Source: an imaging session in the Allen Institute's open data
# Motor cortex follows a drink from the first dry lick to the last

This session was meant to show a mouse learning to control one neuron. That neuron's bursts mattered little, because its resting glow was enough to earn most of the water. Its neighbours were far busier. Of 60 cells watched in the upper layers of motor cortex, 25 divided a drink of water into stages. Eight were active while the tongue worked at a dry spout. Seven fired when water reached the mouth. Six joined late in the long drinks that followed large drops, and four came on when a drink ended.

The tongue keeps a similar rhythm through much of this sequence, so these cells report more than the fact of licking. Two events helped to show what. The experimenter cut the size of the drop partway through, and on one trial the mouse left its drop on the spout.

## The circuit and the experiment

The cells lay 173 µm deep in primary motor cortex, in layer 2/3. This layer combines sensory and other cortical input and passes it to the deeper neurons that reach the brainstem and spinal cord. The mouse, an 11-month-old male, made the red calcium indicator jRGECO1a under the Thy1 promoter, so the cells are presumably mostly excitatory pyramidal neurons. Its serotonin neurons had also been targeted with a green indicator, but nothing here measures serotonin. Activity is given as brightening, the percentage rise in fluorescence above a cell's usual level.

On each trial a waterspout withdrew and a tone sounded. The fluorescence of one chosen cell, the conditioned neuron, then drove the spout back towards the mouth in small steps. If it arrived within 10 seconds, the next lick opened a water valve. Licks went unrecorded for about a second between trials. In published work with this task, mice raise the conditioned neuron's activity within tens of trials, and brief bursts supply most of the spout's travel (Daie and colleagues, 2026 preprint).

This mouse earned 106 rewards in 124 trials over 29 minutes. It seemed to know the apparatus, since it began licking before the spout had fully arrived on 33 of the first 39 trials. Its terms then worsened. The spout was made slower at about trial 24 and again at trial 40, by then needing 3.4 times as much signal for the same speed. The valve opened for 0.30 to 0.35 seconds on trials 5 to 41 (large drops), for 0.10 seconds on trials 48 to 122 (small drops), and for intermediate times otherwise. The mouse's interest faded. On 17 of the 67 successful trials at the slowest setting it left the arrived spout untouched for more than two seconds, once for 77 seconds.

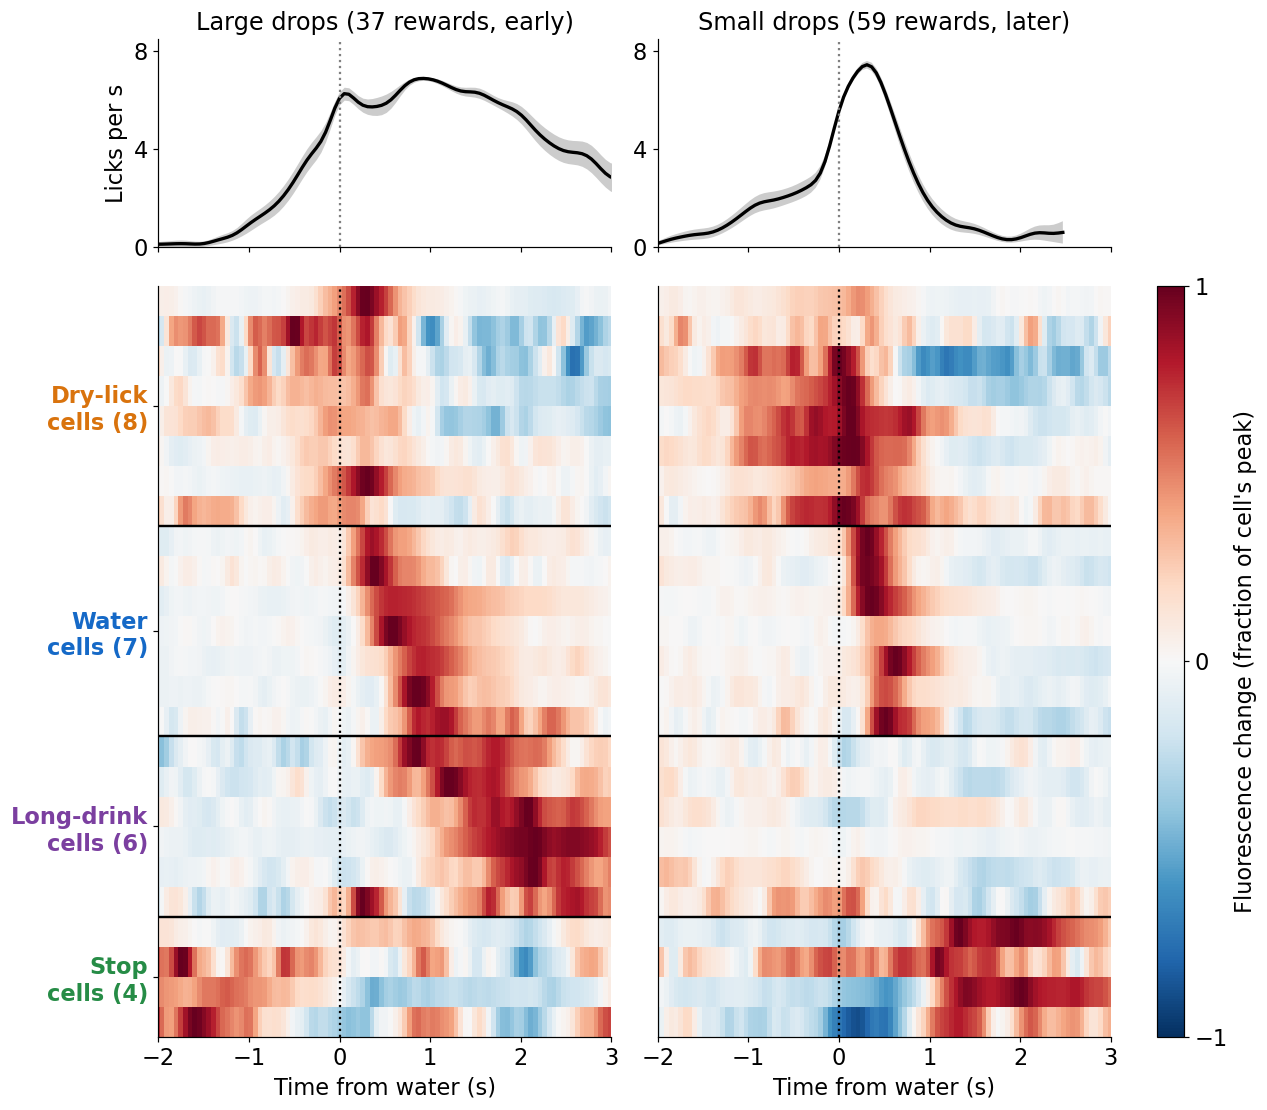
Each row above is one cell, averaged around the moment of water delivery. A cell joined a group if it brightened by about 10% or more at that stage, beyond what chance timing would give. The groups are convenient divisions of a sequence, and a few cells straddle two. Much the same groups emerged from odd and even trials separately, with the long-drink group the least stable. The measurements that follow come from this one session, and the mechanisms are proposals.

## Seven cells respond to water in the mouth

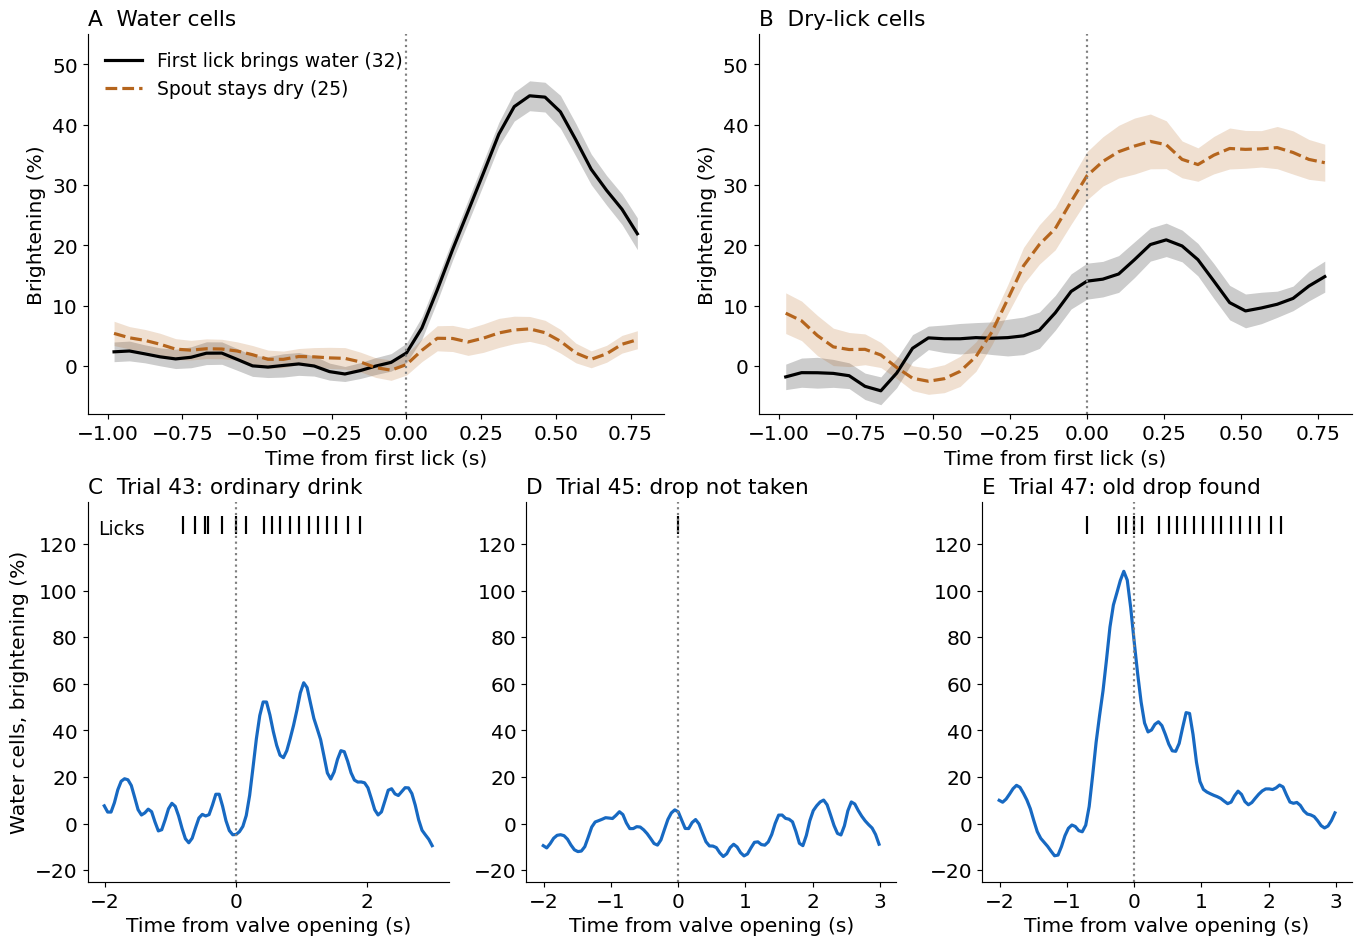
Late in the session, some licking bouts met water at the first touch, while others began early and stayed dry for at least 0.7 seconds. The seven water cells brightened by 37% in the wet bouts and 4% in the dry ones (panel A). The tongue was nearly as busy in both, at 6.8 and 5.9 licks per second, and even the fastest dry bouts gave only 6%. The contrast held on trials that played no part in choosing the cells. Brain movement predicted less than 2% brightening in any of them.

The cells were quick, reaching half their peak 0.12 to 0.40 seconds after a small drop was released. The most dependable one responded to 102 of 104 ordinary drinks, by the standard of exceeding 95% of its dry-bout values.

A valve makes a click, and a click that predicts water could drive such cells. An accident separated the two. On trial 45 something brushed the spout once, the valve opened, and the mouse did not drink. The water cells stayed silent, giving their weakest response of all 106 rewards (panel D). No touch was recorded for the next 22 seconds. Then, on trial 47, the tongue met the approaching spout, which presumably still carried the abandoned drop. The cells brightened by 88% before the valve opened (panel E). On no other trial did they exceed 17% in that half second.

This happened only once, but both halves suggest that the cells follow the fluid and not the click. A possible route is oral touch, since the tongue and jaw region of sensory cortex projects strongly to the matching part of motor cortex (Mayrhofer and colleagues, 2019), though these cells may lie outside that part. They could equally reflect the changed mouth movements that water provokes. Neither account requires an abstract reward signal.

## Eight cells work while the tongue is searching

The dry-lick cells showed the opposite preference, brightening by 36% in dry bouts and 14% in wet ones (panel B). One to two seconds into a large drink they fell to 2% below their usual level, although the tongue was still making almost six licks per second. Two of them, however, first reached their highest peak, 40 to 50%, just after the large drop arrived.

The group did not simply tire. About a second into a bout the cells remained 21% bright if the spout was still dry, against 2% if the mouse was drinking. They also came back, to about 26%, when the mouse licked the presumably empty spout more than four seconds after a drop. The water cells ignored those late licks.

Water cannot explain the whole difference. In dry bouts these cells began rising about 0.3 seconds before the first touch, and were already ahead before the tongue could have learned anything. Those bouts were aimed at a spout that was still some way off. The best guess is that the cells take part in aimed, exploratory tongue movements, especially long reaches, and drop out when the brainstem's lapping rhythm is enough.

The group also held together outside the task. In a separate three-minute recording its members correlated at 0.20 on average, against 0.06 among all 25 drink-related cells. The water cells were about as tightly linked to one another. That suggests shared input or mutual connections, although spontaneous mouth movements could do the same. The two dry-lick cells that peaked after water were so alike that they may be parts of one neuron, but the preference for dry licks survives without them.

## A smaller drop shortens the sequence without weakening its start

A large drop was followed by a median of at least 16 licks over 2.5 seconds (15 of the 37 drinks ran into the unrecorded second), and a small one by 5 licks over 0.7 seconds. Yet the water cells as a group peaked at the same height for both, 41% and 42%, although individual cells gained or lost. Their response to the small drop was briefer and earlier, peaking at about 0.4 seconds instead of 0.8.

The larger difference lay in which cells took part. Six long-drink cells peaked between 0.9 and 2.6 seconds after a large drop, one of them for a second time, and brightened by 23% on average in the later part of the drink. After small drops the same period gave minus 2%. The strongest of them went from 59% to nothing.

The harder task did not silence that cell, because it still responded fully on trials 42 and 43, after the last slowdown. Fading of the image is also unlikely. The long-drink cells lost about a tenth of their resting brightness, but so did the water cells, which kept responding. Continued licking alone did not seem to be enough either. On eight small-drop trials when the mouse kept licking for at least 1.2 seconds, the group reached 3%, against 19% at the same moment after large drops.

In this patch of cortex, then, the amount of water shows mainly in how far the sequence runs. The late cells might follow fluid collecting in the mouth, or repeated swallowing. There is one serious rival. Small drops came later, when the mouse had already drunk a good deal, so drop size and waning thirst cannot be separated.

## Two cells joined the drink, one of them abruptly

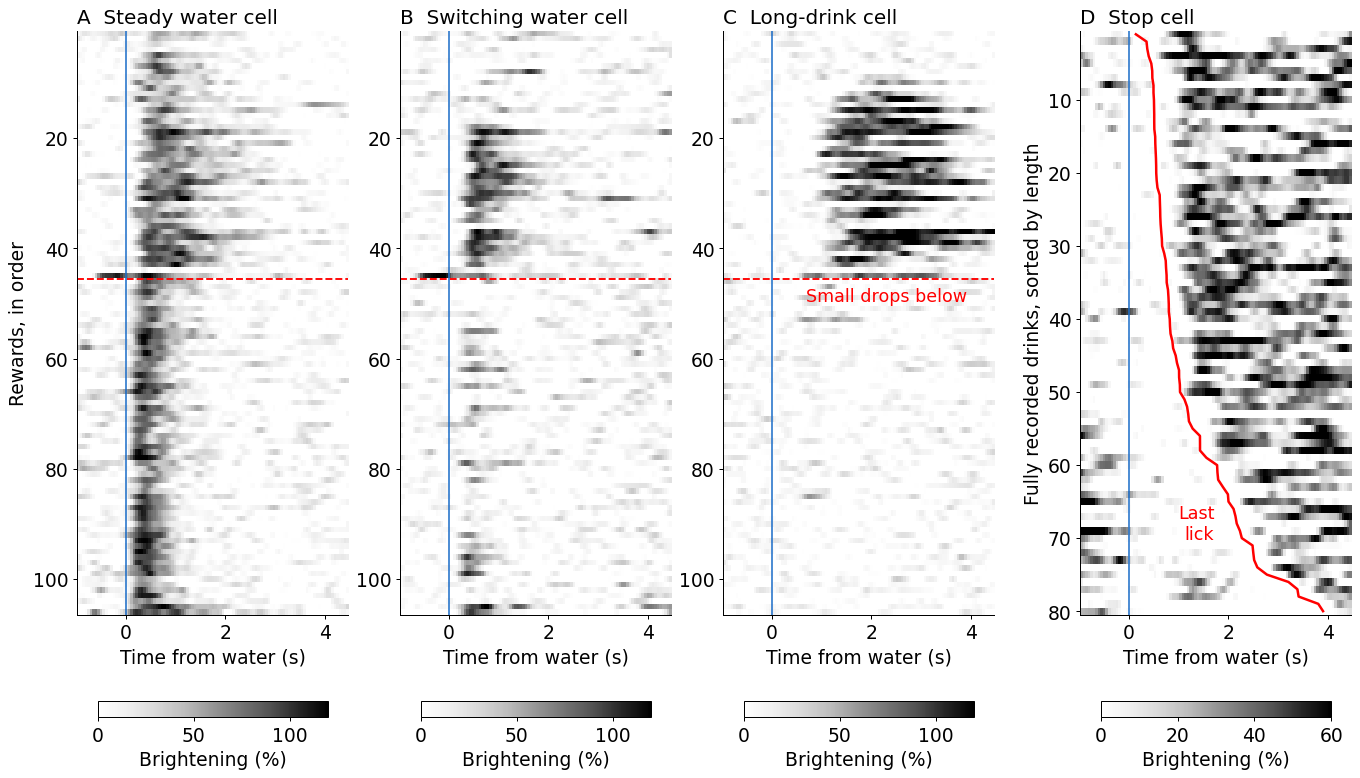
From trial 7 to trial 28 the drop never changed, but the cells answering it did. While the most dependable water cell responded throughout (panel A), another switched on between one trial and the next (panel B). It averaged 8% on trials 7 to 17 and 68% on trials 18 to 28, and its weakest response after the switch exceeded its strongest before. So sharp a step arose in fewer than one in a thousand reorderings of the trials, even allowing for having examined 13 cells. Its resting brightness changed by only 4%, and the focus by about 0.3 µm. With small drops it became intermittent.

The strongest long-drink cell joined earlier and more gradually (panel C). It began to respond on trial 9, two trials after the drop was last enlarged, and built up unevenly, from 5% on trials 7 to 11 to 78% on trials 13 to 28. It had stayed silent through seven seconds of licking after the smaller drop of the very first trial.

Sudden recruitment looks like synaptic plasticity, and it might be. But the drinking changed too. Tongue contacts shortened from 63 to 48 milliseconds over these trials. A brief hitch also appeared in the licking just after water arrived. Its length tracked the switching water cell (rank correlation 0.71), although the first clear hitch came three trials after the switch. Another guess is therefore that the mouse settled into a different way of taking the drop, perhaps pausing to swallow, and that these cells are narrowly tuned to it. Either way, the response to an identical reward can change within the first three minutes of a session.

## Four cells come on when licking stops

After the last lick of a drink, four cells rose by 16 to 39% from their level during licking. The clearest was suppressed during licking and came on about 0.4 seconds after it ended (panel D). It was not timing an interval from the reward, because each extra second of drinking delayed it by 0.9 seconds. The group also rose, by about 20%, after the six fully recorded bouts that yielded no water.

The same four cells gave the four largest responses to the start of a trial, 11 to 17%, when the spout withdrew and the tone sounded. This is why they are also active well before the water in the early, short trials of the first figure. On the 11 trial starts with no recent recorded licking, their response was of similar size but too variable to be sure of.

Both moments mark the end of dealings with the spout. The cells may accompany a return of the jaw or body to a waiting posture, or be released from inhibition that lasts as long as licking does. Some cerebellar neurons are known to ramp up before a licking bout ends (Gaffield and colleagues, 2022). These cortical cells rise afterwards, so they are unlikely to be the command to stop.

Most of the remaining cells dimmed at about this time. Of the 35 outside the four groups, 27 were reliably darker one to two seconds after water, typically by 2 to 3% and mainly after small drops. Brain movement accounts for about a tenth of this. It could be widespread inhibition, but so small and uniform a change could also come from surrounding fibres or from blood flow. No cell reliably marked the 18 failed trials at the moment time ran out, although that is too few trials to exclude weak responses.

## The conditioned neuron earned water by resting

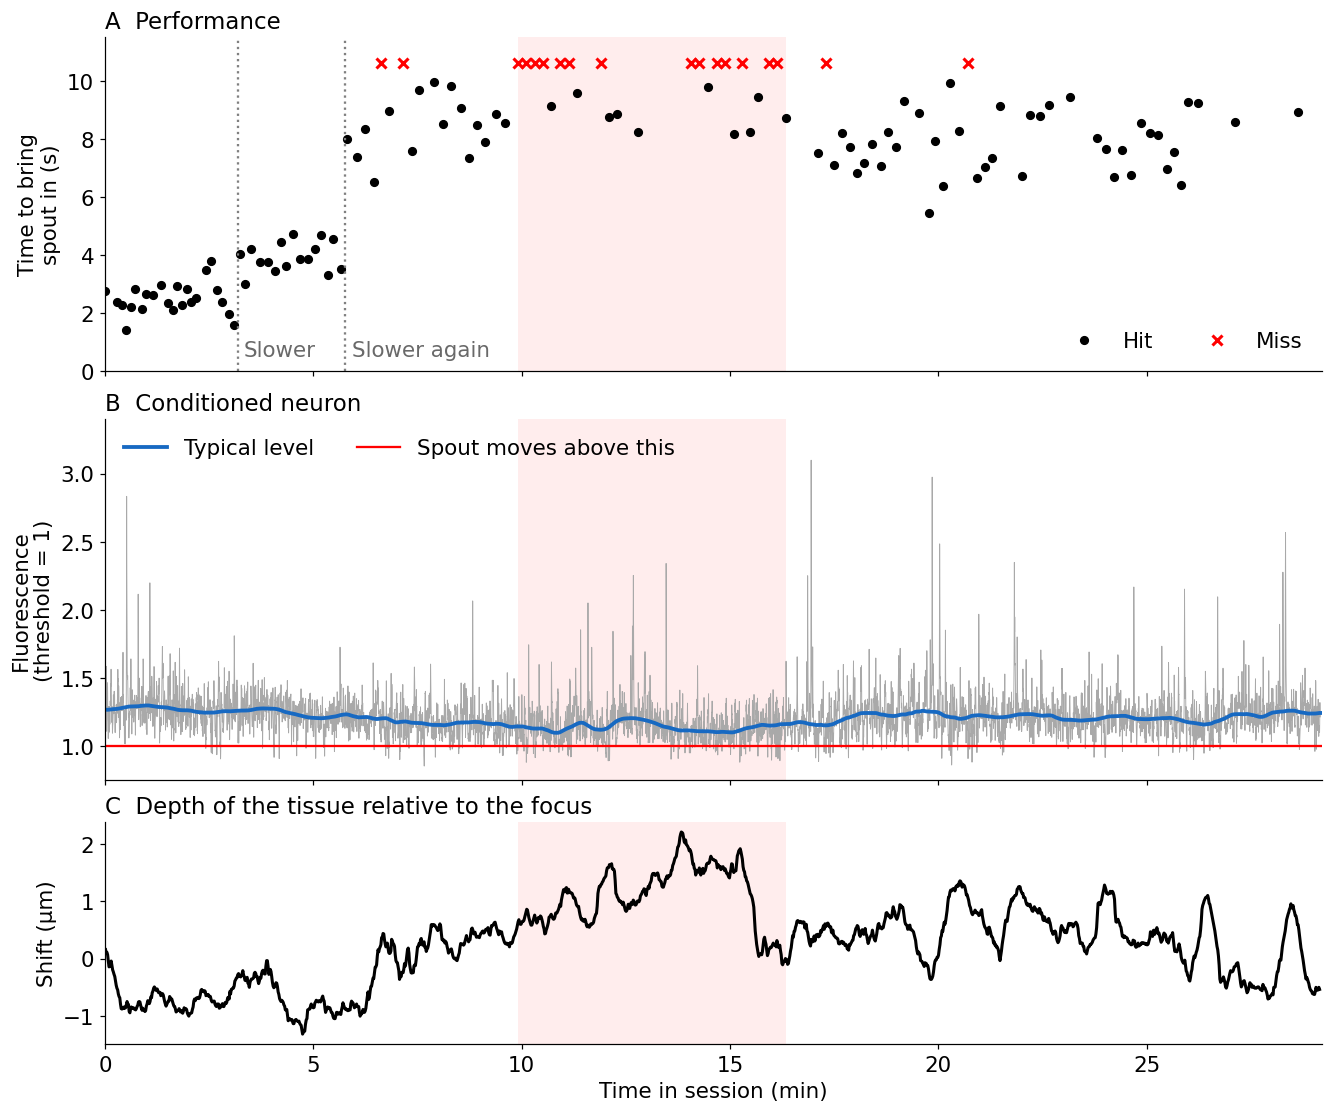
The spout's steps followed the conditioned neuron, and no other cell, throughout the session. But the threshold for movement lay below the cell's resting level. Its typical fluorescence was 20% above threshold, and it exceeded threshold 82% of the time (panel B). The spout therefore crept forward almost whatever the cell did.

The neuron did fire, with 62 clear bursts, about two per minute. It also behaved like a weak dry-lick cell, 13% above its usual level in dry bouts and 7% below it after small drops. But its bursts supplied only about 5% of the spout's travel, and only 25 of the 106 successful approaches contained one. A reconstruction of the spout's movement from the cell's fluorescence matched the outcome of 111 of 124 trials. It gave 107 successes with the bursts and 103 without them.

Even the cell's fluorescence from the recording without a task would have succeeded nearly every time at the slowest setting, in a median of 7.9 seconds. The mouse's real successes at that setting took 8.2 seconds. Bursts thus made little difference to reward, which probably left the circuit little to learn from.

## A slump and recovery that need not mean learning

Performance nevertheless traced a convincing learning curve (panel A). The mouse succeeded on all of the first 39 trials, fell to 9 of 23 on trials 58 to 80 (shaded), and recovered to 42 of the last 44.

At the slowest setting a trial took nearly all the time allowed, so a slight dimming could turn a success into a failure. The conditioned neuron's resting brightness was about 6% higher after the slump than during it. Giving the slump trials that later resting level raises their reconstructed successes from 12 to all 23.

Part of the dimming was probably mechanical. The tissue drifted 2 to 3 µm relative to the focus, and shifted about 1.5 µm back in the sixteenth minute (panel C). At that shift the conditioned neuron brightened by 3% while two other cells dimmed by 15 and 17%, as expected when cells move into and out of focus. But depth accounts for only about half of the 6%, and misses continued for several trials after the shift. The rest could be a rise in steady firing.

Some evidence does favour a real change in the cell. Its gain in resting brightness was one of the two largest among the 60 cells, while the typical cell dimmed by 2%. Its bursts during the approach rose from 1.3 per minute on trials 40 to 80 to 3.4 per minute afterwards, and its activity above rest grew by two to three percentage points. However, it burst about four times per minute, in both periods, while the spout had already arrived and the mouse was ignoring it. The cell thus became more active during the approach, but no more so than when bursts earned nothing. Learning is neither shown nor ruled out.

## What this says about the circuit

Licking-related activity in frontal cortex is well known, and in rat prefrontal cortex much apparent reward activity turns out to follow consumption (Horst and Laubach, 2013). This session shows how finely consumption can be divided within one small patch of layer 2/3. Different cells covered searching, finding water, continuing to drink and stopping, and they brightened by tens of percent. Even the cell that controlled the reward weakly followed the drink.

The proportions should not be generalised, because the experimenter picked these 60 cells by hand in one mouse. Their positions were unavailable, so it is unknown whether the groups cluster. Tongue contacts were the only measure of movement, which leaves swallowing and posture as guesses. The practical lesson is firmer. A change in a motor cortical "reward response" across a session may reflect a change in how the animal drinks, and a rising success rate need not mean that a neuron has learned.

